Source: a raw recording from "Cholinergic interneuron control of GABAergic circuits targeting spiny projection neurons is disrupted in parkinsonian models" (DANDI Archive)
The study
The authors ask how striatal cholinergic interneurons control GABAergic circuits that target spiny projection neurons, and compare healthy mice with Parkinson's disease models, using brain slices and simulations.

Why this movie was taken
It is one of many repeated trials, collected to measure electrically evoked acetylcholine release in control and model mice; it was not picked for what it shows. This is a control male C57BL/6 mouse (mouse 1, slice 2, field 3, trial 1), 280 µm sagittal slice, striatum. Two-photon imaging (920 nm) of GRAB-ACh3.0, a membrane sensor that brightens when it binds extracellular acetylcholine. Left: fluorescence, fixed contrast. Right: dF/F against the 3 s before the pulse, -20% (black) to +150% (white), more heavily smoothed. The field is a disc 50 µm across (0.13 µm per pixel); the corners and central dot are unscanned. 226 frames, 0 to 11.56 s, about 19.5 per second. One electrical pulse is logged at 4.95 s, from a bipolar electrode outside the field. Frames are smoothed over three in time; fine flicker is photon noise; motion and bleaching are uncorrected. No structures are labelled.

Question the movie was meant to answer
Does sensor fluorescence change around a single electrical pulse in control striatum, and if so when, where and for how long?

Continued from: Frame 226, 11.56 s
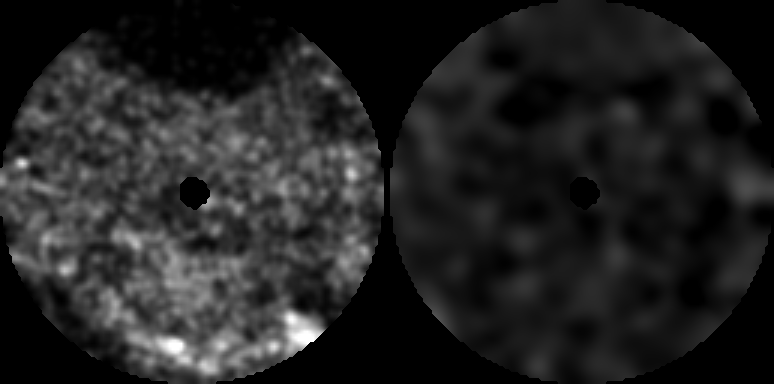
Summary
Cholinergic interneurons are rare, but their dense axons release acetylcholine throughout striatal neuropil. Acetylcholinesterase removes it quickly, while nicotinic and muscarinic receptors pass the signal to GABAergic interneurons, dopamine axons and projection neurons. Here a membrane sensor reported acetylcholine in a 50 µm patch.

Before the pulse the neuropil was at rest: its signal declined by about 5% in the first 2 s, probably by bleaching, and any spontaneous release was too small, brief or scattered to lift the field. With the pulse, logged at 4.95 s, the signal rose over nearly all of the neuropil. It averaged about 10% at 4.93 s, where scanning time and smoothing mix in post-pulse signal, peaked at about 24% at 5.04 s, halved by about 5.24 s, was still about 7% at 5.34 s and was gone by about 6.0 s. Many varicosities probably released acetylcholine together; it was then hydrolysed and diffused away while the sensor emptied. From then to 11.56 s only slow bleaching continued, with no second rise, dip or rebound.

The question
Answered for this trial: yes. Fluorescence rose with the pulse, by about 24% on average against a baseline scatter of about 1%. The change started within about one frame of the pulse, peaked about 0.1 s after it, fell with a time constant of about 0.28 s and ended about 1 s after it. It covered nearly all of the neuropil and was strongest, about 50-73%, in a band beside the unscanned centre and a patch at the disc edge. The unlabelled area gained only about 5% as much light. Three other control recordings show the same time course, with peaks of about 24-77%. The start near the centre recurs in those recordings and probably reflects scan order. The sensor does not identify the source, but the timing fits release from cholinergic axons. Smoothing blurs the onset, and the frames cannot resolve single release sites.

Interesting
1. The rise decayed at a similar rate, 0.2-0.3 s, in four control fields whose peaks differed threefold. Clearance therefore seems to depend little on how much is released. In other striatal slices, partial acetylcholinesterase inhibition prolonged this sensor's signal without changing its single-pulse peak (PMC13449880), so the enzyme probably helps set the decay along with the sensor's unbinding. Confidence is moderate. Graded enzyme block in this preparation would separate the two.

2. The response was uneven: a band and an edge patch rose two to three times more than the rest, although their resting sensor was only slightly dimmer, and the excess then faded faster. Denser or better recruited cholinergic axons could explain it. I am fairly sure of the unevenness in this trial, but unsure of its cause. Repeated trials, then choline acetyltransferase staining of the same field, would show whether the strong areas are fixed and follow the axons.

3. No pause-like dip or synchronised rebound larger than about 1% followed. The pulse may have recruited too few interneurons to alter their firing, or resting tone may occupy too little sensor to reveal a pause. Cell-attached recordings during imaging, plus a muscarinic antagonist to measure tone, would separate these.

4. The unlabelled area has a smooth border that fits a circle about 29 µm across. That exceeds the 15-25 µm of cholinergic cell bodies (PMC8878708) and suits a myelinated fibre bundle, though a vessel is possible. Confidence is low to moderate. Myelin staining would identify it.

